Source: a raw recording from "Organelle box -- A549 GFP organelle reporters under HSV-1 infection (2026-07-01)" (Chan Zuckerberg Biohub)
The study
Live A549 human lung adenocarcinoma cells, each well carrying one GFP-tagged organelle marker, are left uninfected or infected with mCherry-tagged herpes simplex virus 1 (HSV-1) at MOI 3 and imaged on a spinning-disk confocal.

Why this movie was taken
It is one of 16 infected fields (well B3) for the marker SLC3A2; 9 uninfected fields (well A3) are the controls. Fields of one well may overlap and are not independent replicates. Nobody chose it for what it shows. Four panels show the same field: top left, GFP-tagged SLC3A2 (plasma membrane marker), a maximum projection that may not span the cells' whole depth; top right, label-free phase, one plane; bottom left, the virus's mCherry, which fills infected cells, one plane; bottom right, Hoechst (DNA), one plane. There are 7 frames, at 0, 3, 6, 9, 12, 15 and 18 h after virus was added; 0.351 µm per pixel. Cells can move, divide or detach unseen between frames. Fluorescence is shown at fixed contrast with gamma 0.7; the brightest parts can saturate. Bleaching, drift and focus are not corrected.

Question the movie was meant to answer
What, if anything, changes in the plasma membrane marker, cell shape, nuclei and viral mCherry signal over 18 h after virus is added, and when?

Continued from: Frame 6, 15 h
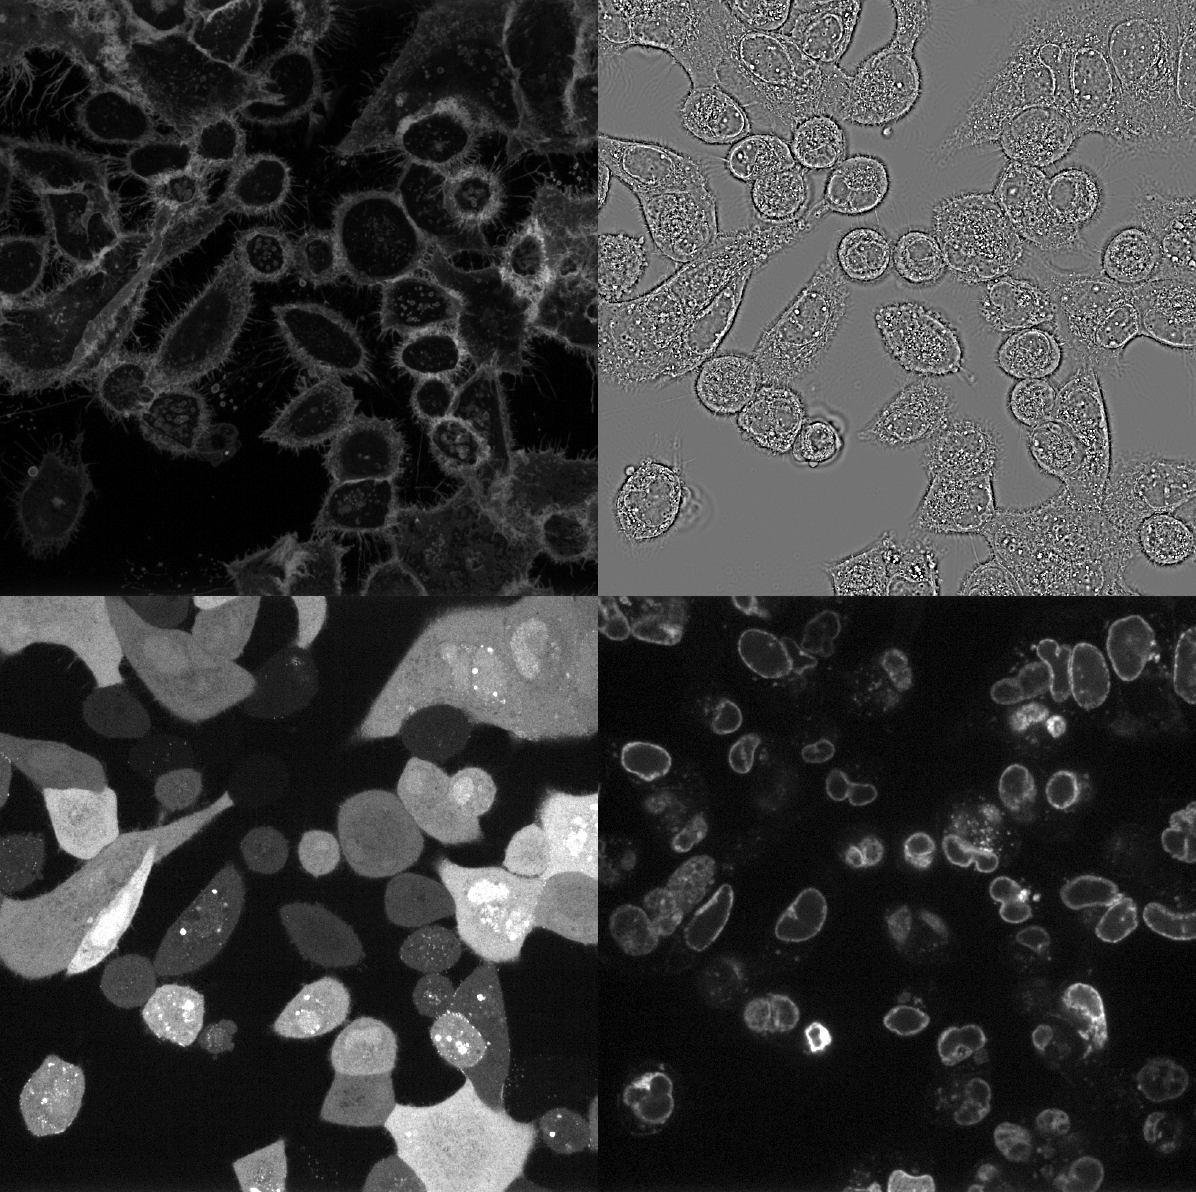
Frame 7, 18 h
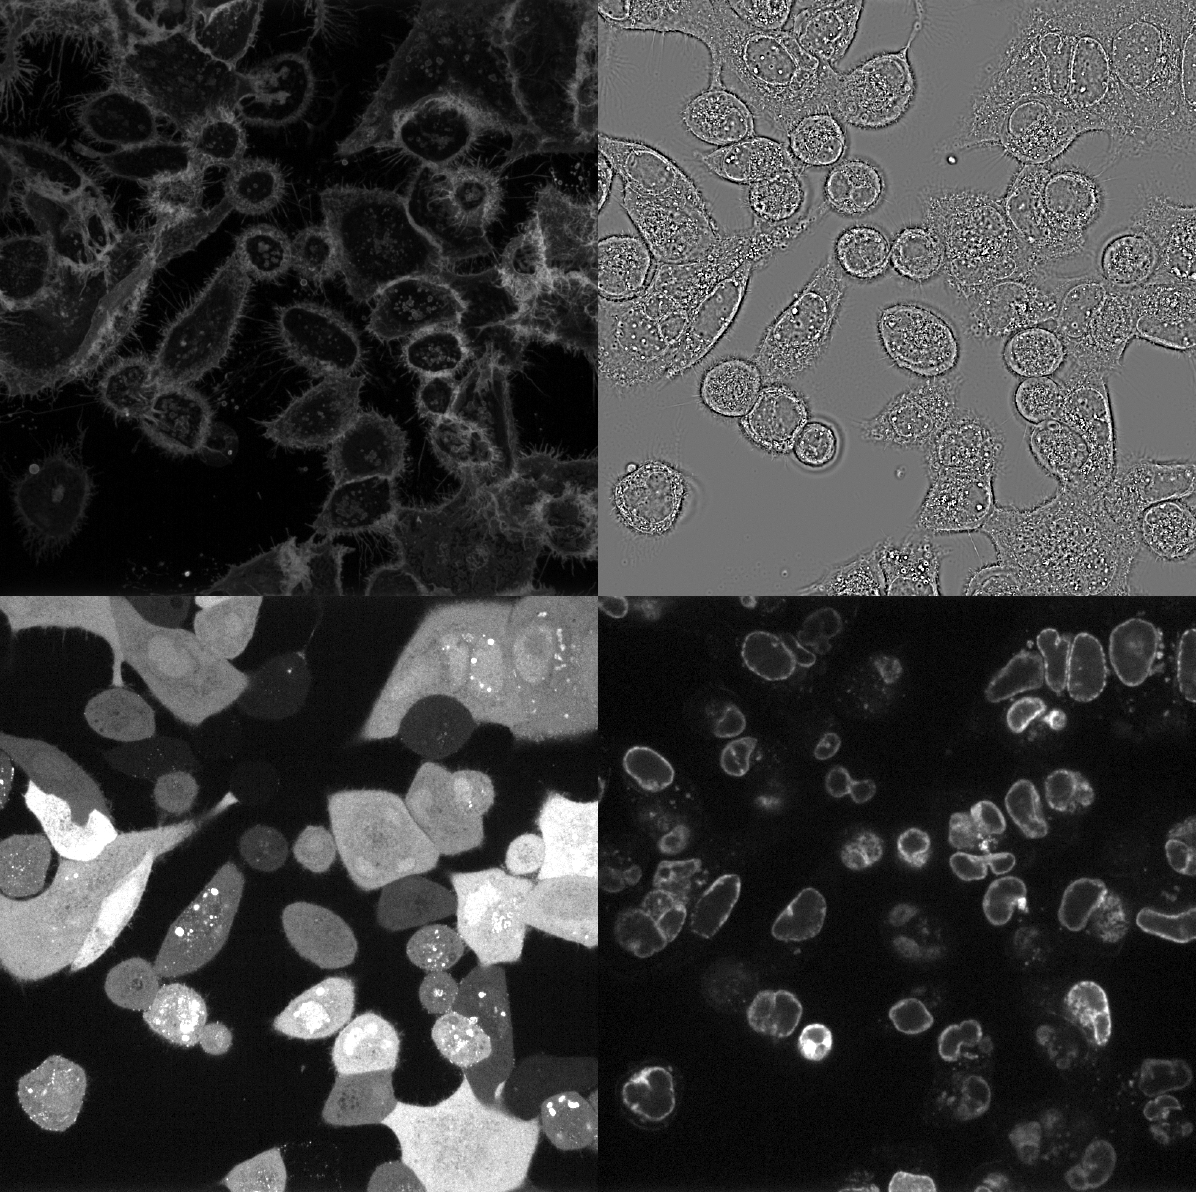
Infection is still advancing. Intermediate cells brighten, including an oval cell in the central gap, but a few rounded cells remain almost reporter-negative. The large multinucleate cell beside that gap brightens and respreads from round to angular against its neighbours, so rounding is reversible even late.

Contact alone does not mix cytoplasm: one intensely positive cell is bent into a crescent by a dim neighbour, yet their mCherry boundary stays sharp. Beside it, a bright slender cell holds its level while its broad neighbour brightens, and the boundary between them also persists, so the gain there looks like the neighbour's own expression rather than fusion.

The formerly blebbed cell at the gap is now smooth and round, about twice as bright in mCherry, and its nucleus has grown again by over half in cross-section, with large DNA-poor cavities. Recovery of shape and continued expression fit productive infection, and nuclear enlargement is known late in HSV-1 infection (PMC6832731).

Rims persist in many nuclei, and mCherry bodies and diffuse signal still fill several rimmed interiors. SLC3A2 still marks edges and spikes, with dots and rings over several cell centres. Its overall signal has levelled off at about 30% of the 0 h value, so the marker is substantially reduced as well as redistributed.

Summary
HSV-1 delivers its DNA to the nucleus, where viral expression and replication reorganise chromatin while the cell's adhesion and surface change. At 0 h these A549 cells formed a cycling sheet outlined by SLC3A2, some already with lobed nuclei. A few non-mitotic cells had rounded by 3 h, when mCherry was at most a trace in one cell. By 6 h about seven or eight cells expressed weak reporter, the sheet was pulling apart and leaving SLC3A2-bearing retraction fibres, and SLC3A2 signal over the cells had halved. Around twenty or more cells were positive at 9 h, most by 12 h and nearly all by 15 h, although intensity stayed very uneven at 18 h. DNA-poor cavities seen at 6 h expanded by 9 h, and Hoechst rims became common from 12 to 18 h, consistent with replication compartments pushing chromatin outward. Contraction slowed after 9 h, and some rounded cells later respread. At least two multinucleate cells appeared between 9 and 12 h, probably through fusion. Virus production itself was not visible.

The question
The movie answers most of it. mCherry is essentially absent at 3 h, present at 6 h and widespread at 9 h. Chromatin marginates from 6 to 9 h and rims are common by 12 h, in line with replication compartments enlarging from 6 h in other cells (PMC6832731). Shape changes from 3 h, most strongly by 6 to 9 h, and partly reverses at 15 to 18 h. SLC3A2 over cell-covered area falls to about 80% at 3 h, 50% at 6 h, 40% at 9 h and 30% at 15 to 18 h, while persisting at edges and appearing as dots and rings over cell centres. Two other fields of the infected well show the same early fall. In three uninfected fields the cells keep spreading or filling gaps, mCherry stays at background, and SLC3A2 shows no such loss. The late control nuclei inspected lack rims, and divisions continue. Bleaching and handling therefore do not explain the main changes, though this compares one well with one well. Rounding moves some membrane out of the projection, but flat membrane dims too; whether SLC3A2 is made less, degraded or internalised is not shown.

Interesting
Contraction is uncoupled from reporter level: negative cells round early, bright cells stay flat, and some respread late. SLC3A2 likewise falls most steeply before most cells show mCherry. Entry, incoming viral proteins or immediate-early proteins might disturb adhesion and surface protein supply before mCherry matures. I am confident of the mismatch, not its cause. Frequent imaging with UV-inactivated virus and an actin marker, plus surface labelling of SLC3A2, would separate these.

Multinucleate cells form where two or three outlined cells stood, some still reporter-negative, and mCherry evens out within one, while sharp boundaries persist between other touching cells. Fusion is likely. CD98 was also named a fusion regulatory protein in other viral systems, so the tagged protein might matter. Mixing differently labelled cells, blocking glycoprotein B or H, and depleting SLC3A2 would test this.

Many large mCherry bodies lie within Hoechst-rimmed nuclei, some from 9 h, and several nuclei outshine their cytoplasm, whereas other puncta line contacts or sit outside nuclei. The large bodies are probably reporter or a tagged viral protein gathered in nuclear viral compartments; tagged capsid protein can form nuclear aggregates (PMC3432071). Confidence is moderate. Confocal stacks with ICP8, lamin and LAMP1 staining would distinguish them.

